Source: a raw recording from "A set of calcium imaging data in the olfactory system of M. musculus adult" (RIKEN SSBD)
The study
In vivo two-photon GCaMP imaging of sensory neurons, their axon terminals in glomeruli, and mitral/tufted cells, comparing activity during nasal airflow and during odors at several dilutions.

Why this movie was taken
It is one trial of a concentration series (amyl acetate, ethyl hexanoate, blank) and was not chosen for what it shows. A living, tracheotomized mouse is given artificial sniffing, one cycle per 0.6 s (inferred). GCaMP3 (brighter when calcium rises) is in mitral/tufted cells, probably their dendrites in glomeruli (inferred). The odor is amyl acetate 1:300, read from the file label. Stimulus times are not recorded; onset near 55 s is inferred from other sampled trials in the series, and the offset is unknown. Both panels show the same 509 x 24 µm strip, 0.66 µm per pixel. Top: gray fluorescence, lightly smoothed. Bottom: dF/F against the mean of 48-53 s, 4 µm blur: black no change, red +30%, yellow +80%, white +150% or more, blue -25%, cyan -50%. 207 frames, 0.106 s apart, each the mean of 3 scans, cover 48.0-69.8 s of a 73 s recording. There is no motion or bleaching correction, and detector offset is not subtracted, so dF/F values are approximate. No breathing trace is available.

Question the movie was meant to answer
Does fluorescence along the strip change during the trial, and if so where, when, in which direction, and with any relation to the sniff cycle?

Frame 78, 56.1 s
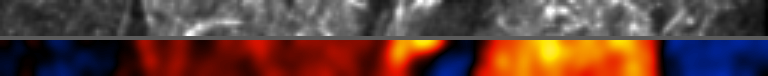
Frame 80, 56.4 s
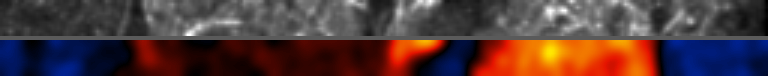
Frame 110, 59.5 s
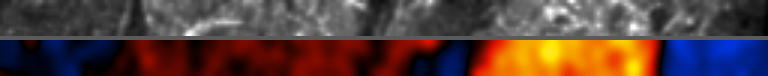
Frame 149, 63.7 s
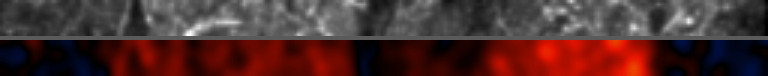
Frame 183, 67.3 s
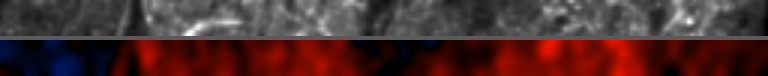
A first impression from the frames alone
The opposite-end neuropil fires a short train of bouts as the main response breaks off, while the broad domain dips. Seen: neuropil that changed only weakly during odor rises about 20% in three bouts near 61.5, 62.1 and 62.7 s, about one cycle apart, then quiets. At 61.7 s the adjoining broad domain is below baseline. Inference: an OFF response or release from inhibition paced by sniffing would fit, and the broad domain's dip could be inhibition from the newly active neighbour. A residue or valve artefact at odor offset could also act as a new stimulus. The offset time is not recorded.

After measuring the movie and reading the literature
One glomerulus brightens when the odor response fades
As the main amyl acetate response starts to fade, a neighbouring glomerulus that the odor had first slightly dimmed brightens for one to two seconds on top of the sniffing rhythm it already showed; this was seen in three of three amyl acetate trials and not in the one blank, all in one mouse.

What cannot be tested comes first: there are no valve or airflow traces, odor duration is not varied, the sensory terminals are not imaged, and each dose has one trial in one mouse. Odor offset is therefore inferred and mechanism is open.

The left-end glomerulus follows artificial sniffing before any odor arrives, swinging by about 8% every 0.60 s, nearly opposite to its neighbours. Amyl acetate 1:300 strongly excites one domain, suppresses the right-end domain, and briefly pushes the left-end glomerulus down, to -13%.

As the main response starts to fade, the left-end glomerulus brightens from about 0 to +24% averaged over cycles, with peaks near +40% at 61.5, 62.1 and 62.7 s. The step is more than four times the largest pre-odor step, fills the glomerulus, stops at its border, and comes without image movement. It occurs in 3 of 3 amyl acetate trials and 0 of 1 blank. Three-scan averaging and light smoothing cannot create a 24% rise confined to one glomerulus.

Two parts of the description fail. The three bouts are cycles of the existing rhythm on a raised mean, about twice as large as before odor; further cycles follow, and their phase is 42 degrees early, beyond the pre-odor range. The broad domain's single-frame dip is mostly its sniff trough; with the cycle removed, a clear fall, still above baseline, is left in 1 of 3 trials. Inhibition by the left-end glomerulus is not supported: when ethyl hexanoate drives that one by 211%, the broad mean hardly changes, although its rhythm inverts.

The event is best read as an OFF response. Release from suppression is narrowly favoured: the onset dip and the late rise are both largest at the strongest dose. Against it, net suppression just before the rise is seen in 0 of 3 trials, and at the two weaker doses the onset rise is larger than the late one. That fits a close rival, in which fading odor passes through a weak range that excites this glomerulus. The apparent order of peak times by dose does not survive longer averaging. A valve or residue stimulus is less likely given the blank, whose valve sequence is unknown.

Post-odor responses are established. The nearest paper opened reports mitral/tufted glomeruli with OFF responses and suggests release of inhibition; OFF responses are also known in juxtaglomerular cells and mitral cells. The source paper could not be read. What may be left as new is small: the OFF rise takes the form of an enlarged airflow rhythm.

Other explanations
(a) Falling odor passes through a weak range that excites this glomerulus. About 35%. FOR: during odor it is least active at 1:300 and most at 1:2700 (56.4-57.6 s: -2.3, +10.7, +17.2%), with onset rises at the weaker doses; this also fits the absence of net suppression just before the event. The bump's peak ordered by dose (62.28, 61.75, 61.54 s), but that order is fragile: with a 17-frame average 1:300 and 1:900 tie at 62.18 s (1:2700 61.86 s). AGAINST: 1:2700, the dose that should be most nearly weak already, still gives a late rise of similar height. Can coexist with release.
(b) Valve switch, pressure step or residue as a new stimulus. About 10%. AGAINST: 0 of 1 blank, rhythm uninterrupted. FOR: the blank's valve sequence is unknown and this glomerulus is very sensitive to another ester, ethyl hexanoate.
(c) A late ON response at a fixed time: about 5%; all trials share timing, so not excluded.
(d) Motion, focus, bleaching, display, averaging: under 3% for the rise (shift 0.2 um or less, sharp edge, neighbours differ). Display thresholds do make the rhythm look like discrete bouts.
(e) Separate claim, broad-domain dip as inhibition from the left-end glomerulus: about 5%. Dip clear in 1 of 3 trials; with ethyl hexanoate the left-end glomerulus rises 211% while the broad mean is -3.2% (55.6-57.4 s) and +6.8% (57-61 s). Against my dismissal: in that trial the broad domain's sniff rhythm weakens and inverts (amplitude 9.5 to 6.2%, 45 to -166 degrees), so some odor-specific interaction or overlap is possible.

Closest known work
All read as passages, none in full. Nearest: PMC13066794 (opened): mouse mitral/tufted glomerular GCaMP imaging; distinct glomeruli respond to onset and offset, ON and OFF anticorrelated, release of odor-evoked inhibition suggested. Same phenomenon and cells; differs in awake mice, fixed concentrations, and dose dependence stated as untested. PMC3578271 (opened): juxtaglomerular OFF responses to isoamyl acetate that follow stimulus duration; other cell class. PMC4219419 (opened): mitral cells occasionally show off-responses; none in almost 1000 external tufted cell-odor pairs. PMC6397952 (opened): mitral/tufted cells signalling concentration decreases. PMC3610170 (opened): apparent offset responses from sniff bursts in awake mice, which artificial sniffing should remove. PMC11908152 (opened): mitral/tufted glomeruli with decreasing and non-monotonic dose responses, relevant to rival (a). PMC8059884 (opened): diverse glutamate dynamics on mitral/tufted dendrites. PMC7335155 (opened): receptor antagonism, no passage on rebound.

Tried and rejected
Motion or focus shift (a check failed on a software argument). Duplicated frames and saturation. Edge bleed, by sub-regions. A separate bout generator: same period before odor. Strict phase preservation: rejected against pre-odor windows. Dose-ordered peak time: not robust to averaging length. A repeatable broad-domain dip: clear in 1 of 3. Left-to-broad inhibition, against the ethyl hexanoate trial. Free-breathing sniff bursts are unlikely because the airflow rhythm is imposed and its period is stable.

